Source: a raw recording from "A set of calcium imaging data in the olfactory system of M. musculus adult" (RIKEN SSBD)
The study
In vivo two-photon GCaMP imaging of the adult mouse olfactory system (sensory neurons, their axon terminals in glomeruli, and mitral/tufted cells), comparing activity during nasal airflow and during odors at several dilutions.

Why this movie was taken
It is one of many recordings, in a series pairing odor mixtures with periodic or continuous airflow. Here: mitral/tufted cells (dendrites in glomeruli, inferred), amyl acetate + valeraldehyde mixture 'AAval' 1:100000 (from the file label; proportions unknown), and periodic airflow, one artificial sniff per 0.6 s (inferred). GCaMP (variant not recorded) brightens when calcium rises. Both panels show the same 509 x 24 µm strip, 0.66 µm per pixel. Top: fluorescence, gray, lightly smoothed. Bottom: dF/F against the mean of 41-46 s, blurred by 4 µm: black no change, red +30%, yellow +80%, white +150% or more, blue -25%, cyan -50%. 188 frames, 0.106 s apart (each the mean of 3 scans), cover 41.0-60.8 s of a 315 s recording. Stimulus times are not recorded; the first of six odor presentations is inferred at about 48 s. No breathing trace; no motion or bleaching correction.

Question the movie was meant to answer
Does the calcium signal change over time with periodic airflow and around the inferred odor time, and if so, where in the strip and how?

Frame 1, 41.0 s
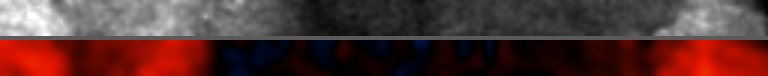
The strip crosses the glomerular layer of the olfactory bulb, where mitral and tufted cells spread their apical dendritic tufts into glomeruli. Each glomerulus collects axons from sensory neurons expressing one odorant receptor. From other work, those axons release glutamate onto the tufts, depolarizing them and admitting calcium through NMDA receptors and voltage-gated channels, while periglomerular and short-axon cells restrain the response. Sensory neurons can also respond to airflow itself, through mechanical sensitivity or traces of odor in the air, so glomeruli may follow each artificial sniff before odor arrives. The experiment asks how that airflow rhythm interacts with a dilute amyl acetate and valeraldehyde mixture.

Before the inferred odor time, calcium is already raised in particular glomeruli. GCaMP stands roughly 25–30% above its 41–46 s mean in most of the bright neuropil at both ends of the strip, including what are probably two neighbouring glomeruli at one end, with a stretch between their strongest parts raised only about half as much. The roughly 290 µm between the two ends stays near its mean. This patchiness argues against a uniform brightness change and suggests that these tufts share a strong input. Because the reference mean includes this moment, they are probably near the crest of a fluctuation, perhaps a sniff-driven one; a single frame cannot show whether it repeats every 0.6 s.

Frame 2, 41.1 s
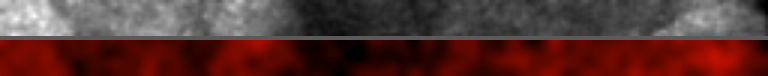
Calcium is now falling in the tufts that were high a moment ago and rising in their neighbours, so glomeruli in this strip are not in step. At the end with two probable glomeruli, dF/F drops from about 25–30% to roughly 10–15%, while the next patch of neuropil, about 50–60 µm wide, climbs from its mean to about 15%. The switch happens along one sharp border, which suggests a third glomerulus with its own timing and corrects my earlier treatment of that stretch as part of a uniform quiet zone. Calcium also rises through much of the dim middle, while the glomerulus at the far end stays raised but declines.

Different delays within one sniff could explain this, probably set by receptor input and local inhibition. Tissue moving in depth could contribute to so fast a change, and two frames cannot establish a 0.6 s rhythm.

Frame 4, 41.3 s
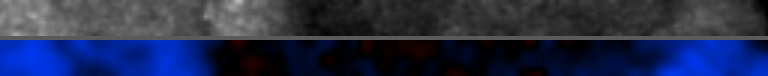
Calcium is being cleared from the tufts at both ends of the strip, while the third glomerulus and the dim neuropil beyond it follow the same course about one frame later. In 0.2 s the two neighbouring glomeruli and the far-end glomerulus fall from roughly 10–17% above their mean to about 13–21% below it. The third glomerulus is still about 14% up when they have already crossed the mean, and only then drops to about its own mean. The border between early and late tufts stays sharp and in place, so sideways drift is unlikely, though movement in depth is not excluded.

Input to the early glomeruli has probably stopped, leaving pumps and exchangers to extrude calcium, perhaps helped by periglomerular inhibition. The dip below the mean need not be inhibition: the mean includes the peaks, so this is probably the trough of a large fluctuation. A swing this fast would fit a 0.6 s sniff cycle, but no repeat has been seen yet.

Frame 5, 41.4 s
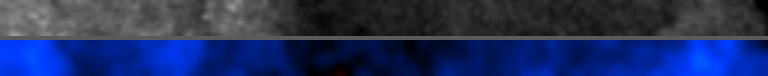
Calcium has now fallen below its mean in the late tufts too, so nearly all the bright neuropil shares one trough. The third glomerulus drops from about its mean to roughly 10–15% below it, and the once-sharp border with its early neighbour has softened. Its fall came about one frame after theirs, which supports a delayed version of the same fluctuation rather than a separate response. Its tufts probably received input later or longer, and extrusion is now catching up.

The early glomeruli have stopped falling steeply: they stay about 10–30% below their mean, deepest at the outer end and in the far-end glomerulus. Between these low patches, one stretch of the early pair has eased slightly upward, perhaps the start of recovery, though so small a change could be noise. The dim middle is split, its part nearer the third glomerulus staying near its mean while the rest sags by about 10%. If airflow drives this swing, the early glomeruli should rise again within the next frame or two.

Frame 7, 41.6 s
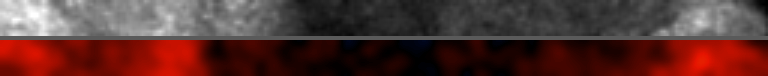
Airflow-driven input has probably returned to the early glomeruli, as the 0.6 s rhythm predicted. Calcium in the tufts at both ends jumps from about 10–30% below the mean to roughly 10–20% above it within one frame, then climbs more slowly to 20–30% in the strongest patches. The steep rise fits near-synchronous glutamate release from the sensory axons, and the slowing suggests a crest about 0.6 s after the first one. That is only one repeat, before the inferred odor time.

The third glomerulus and most of the dim neuropil are still about 10% below their mean when the early tufts have already risen, and reach or slightly pass it only a frame later. The sharp border is back, so the delay itself repeats, which makes depth movement alone less likely.

The stretch inside the early pair that I read as perhaps starting to recover now rises least, so its tufts probably just swing less.

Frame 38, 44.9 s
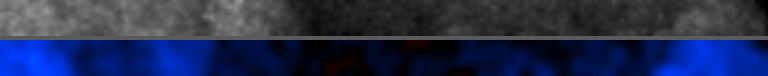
The glomeruli hold a stable airflow rhythm rather than drifting to a new level, so the current low is one trough among many. The early tufts still crest about 20–30% above their mean, and their crests at 41.0, 41.6 and 44.6 s fit whole multiples of 0.6 s, making airflow-driven input much more likely than a chance fluctuation. No adaptation or build-up is evident before the inferred odor time.

Each cycle is lopsided: calcium climbs from trough to crest in about 0.2 s, then falls over 0.3–0.4 s. That fits a brief glutamate-driven influx followed by slower extrusion and GCaMP decay.

The third glomerulus and much of the dim neuropil still lag by about one frame, staying slightly raised as the early tufts pass below their mean. The dim stretch therefore swings weakly, by roughly 10%, and is not quiet as I first described it. Breathing-like depth movement could share this rhythm, but would not readily produce the persistent delay at a fixed border.

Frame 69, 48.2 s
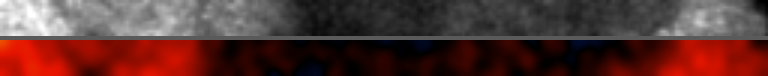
The glomeruli are still driven by airflow, and no separate odor response has emerged at about the inferred odor time. The early tufts crest at 47.6 and again at 48.2 s, just under 30% above their mean, slightly more at the outermost edge. This keeps the 0.6 s rhythm and roughly the earlier crest height. The intervening trough, also just under 30% below the mean in the outer glomerulus, matches earlier ones, so neither the drive nor the clearance has visibly changed. The odor has probably not reached the sensory neurons yet, or adds too little input to detect.

The third glomerulus keeps its delay: its tufts are still about 10% below their mean when the early pair has begun rising, and they stay raised after the outer early glomerulus has fallen. During that fall the inner member of the early pair lingers about 5% above its mean while the outer and far-end glomeruli have reached or passed theirs. Over the cycles so far these three crest within about 0.02 s of one another, so this is probably one-cycle variation rather than longer input or slower clearance.

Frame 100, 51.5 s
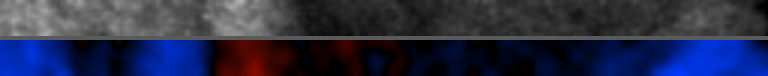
The odor now strongly drives part of this strip, in two bursts about 0.6 s apart, while other glomeruli lose their airflow crests. At 48.6 s, with the early tufts still in their trough, the dim neuropil jumps to 40–55% above its mean. It reaches about 85–105% by 48.8 s, falls to about 30%, and peaks as high again at 49.4 s. A seam that brightens less suggests at least two glomeruli whose receptors detect the mixture. With airflow alone these tufts trailed the early ones by 0.1 s; now they lead, probably because strong input brings them to threshold sooner, although odor arrival could set the order. The stretch inside the early pair proves to be a separate glomerulus: it rises a frame later to about 90%, but only 40% on the second burst. The far-end glomerulus reaches about 65%, then 45%; the inner margin keeps its usual crests.

The outer glomerulus twice reaches only its mean, and the third stays 9–23% below its own. Mixtures can antagonize sensory neurons [PMC7335155], and suppression of these cells can mirror reduced glutamate input [PMC8059884]; local inhibition is also possible.

The outer crest returns on the beat at 50.0 s. The third rebounds to 26% at 50.1 and 50.7 s, about twice its usual crest, while the dim tufts undershoot by up to 15% for about 1 s.

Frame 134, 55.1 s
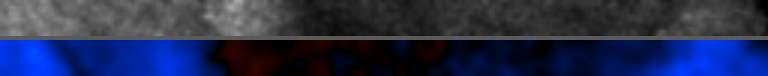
Airflow alone again paces every glomerulus, and the odor bursts have left no sustained rise. The dim odor-responsive tufts are back to their weak, late swing of about 10% or less. The outer early glomerulus crests at 54.8 s, six 0.6 s cycles after 51.2 s, a little under 30%, and falls 20–25% below its mean by 55.1 s.

Two small after-effects may remain. The third glomerulus crests at about 14–20%, below its rebound but mostly above its usual 10–16%, which could be fading disinhibition or recovering input. The far-end glomerulus and the odor-responsive one inside the early pair crest lower than before the odor, near 16–19% and 5–12%, so their strongly driven sensory neurons or synapses may be adapted; bleaching or slow drift is an alternative.

The inner margin of the early pair peaks at only about 10% at 54.8 s, with a sharp border, though it still falls about 20% below its mean. Its other recent crests reached about 20–28%, so this is probably one-cycle variation. The third glomerulus peaks 0.1–0.2 s after the outer one, near 16%, and is almost back at its mean by 55.1 s.

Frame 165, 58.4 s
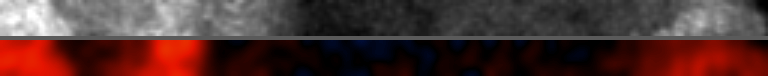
Airflow still paces the tufts almost 10 s after the odor bursts began, and no further odor response appears. The outer early glomerulus crests near 30% at 57.7 and 58.4 s, falls a little under 30% below its mean between them, and keeps the 0.6 s rhythm at its pre-odor size. The third glomerulus crests at about 20% from 56.0 to 57.3 s but only 14% at 57.9 s, its pre-odor range, so little of its enhanced response probably remains.

The inner member's margin beside the third glomerulus now matches the outer crest, so its weak peak near 55 s was one-cycle variation, not lasting loss of input. In the last cycle that margin also leads: at 58.3 s it is already about 12% raised while the outer glomerulus is near its mean and the far-end one is still below it. Averaged over neighbouring cycles, the margin and the outer glomerulus differ by only about 0.01 s, so any lead is very small.

The third glomerulus and dim neuropil still peak last, about 0.1 s after the early pair. Receptor drive and local inhibition probably set these delays.

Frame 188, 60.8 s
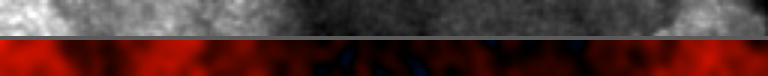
Airflow still paces the tufts at the end of the clip, about 11 s after the odor bursts ended, with no second odor response. The outer early glomerulus crests near 30% at 60.2 s, three 0.6 s cycles after 58.4 s, falls about 23% below its mean by 60.5 s and is up again at 60.7 s. Most of that rise fits within one frame, as expected from near-synchronous glutamate release followed by slower extrusion and GCaMP decay.

The inner margin may again lead slightly: it is already down to about 15% at 60.2 s, and slightly exceeds the outer glomerulus at 60.7 s, though the average difference is only about 0.01 s. The far-end glomerulus rises slightly later and still crests a little lower than before the odor. The third glomerulus and dim neuropil peak about one frame after the outer crest, and the third's crests are now 12% or less, so its post-odor enhancement is gone.

Here, each glomerulus holds a stable sniff-locked timing that the odor interrupted for only about two sniffs. The tufts most excited by the mixture are not those that follow airflow best, so the two kinds of input map differently across this strip.

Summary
Sensory axons release glutamate onto mitral/tufted tufts in glomeruli, admitting calcium that pumps and exchangers then clear. Here, airflow alone drives this cycle: tufts at both ends of the strip rise about 20–30% above their mean and fall about as far below it every 0.6 s. A third glomerulus (crests 10–16%) and the dim neuropil (10% or less) follow about 0.1 s later.

The odor breaks in from 48.6 to about 49.9 s. In two bursts, near 48.8 and 49.4 s, the dim neuropil, probably at least two glomeruli, rises to about 85–105%; a glomerulus inside the early pair reaches about 90% then 40%, and the far-end one about 65% then 45%. The outer glomerulus loses two crests and the third stays below its mean. Full outer crests return at 50.0 s on the original beat. The third rebounds to about 26%, and the dim tufts undershoot for about 1 s. The airflow rhythm then continues to 60.8 s.

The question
Yes. Calcium follows periodic airflow, strongly at both ends, later in the third glomerulus and weakly between. Around the inferred odor time it changes sharply and differently in each place: large rises in the dim middle, inside the early pair and at the far end, suppression in the outer and third glomeruli, then rebound or undershoot. Crests, troughs and lag show at 41.0, 41.4 and 60.8 s; the odor response shows at 48.8 and 49.5 s.

Companion recordings of the similarly labelled VALaa mixture and of continuous airflow support this. The rhythm is absent under continuous airflow, while the dim middle and the glomerulus inside the early pair still respond in two bursts, so odor delivery itself is probably pulsed. The lost crests and the rebound recur in the other periodic recording; under continuous airflow the third glomerulus shows neither clear suppression nor rebound. The exact onset, each component's contribution and any movement in depth remain unmeasured.

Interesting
1. *Odor suppresses the airflow response in some glomeruli.* The outer and third glomeruli lose two sniff-driven crests, then keep the beat. The mixture may inhibit their sensory neurons, since antagonism is widespread there [PMC7335155], or reduce glutamate release; in other work, suppressed mitral/tufted calcium nearly always came with suppressed glutamate signals [PMC8059884]. Lateral inhibition is the alternative. The loss is certain, the mechanism is not. Imaging sensory axon terminals, then blocking GABA receptors, would separate these.

2. *Odor reverses the order of firing within a sniff.* The dim glomeruli lag by 0.1 s with airflow but rise before the early ones when odor arrives, also in the other periodic recording. Strong receptor drive could advance their phase; odor arriving before the airflow peak could do the same. The reversal is fairly certain. Vary odor concentration and its timing against the sniff at a higher frame rate.

3. *The third glomerulus rebounds.* Its first two crests after the odor are about twice normal, then shrink over later sniffs. Sensory neurons released from inhibition, or tufts released from local inhibition, could overshoot. The rebound is fairly certain, its cause speculative. Test single components and longer pulses.

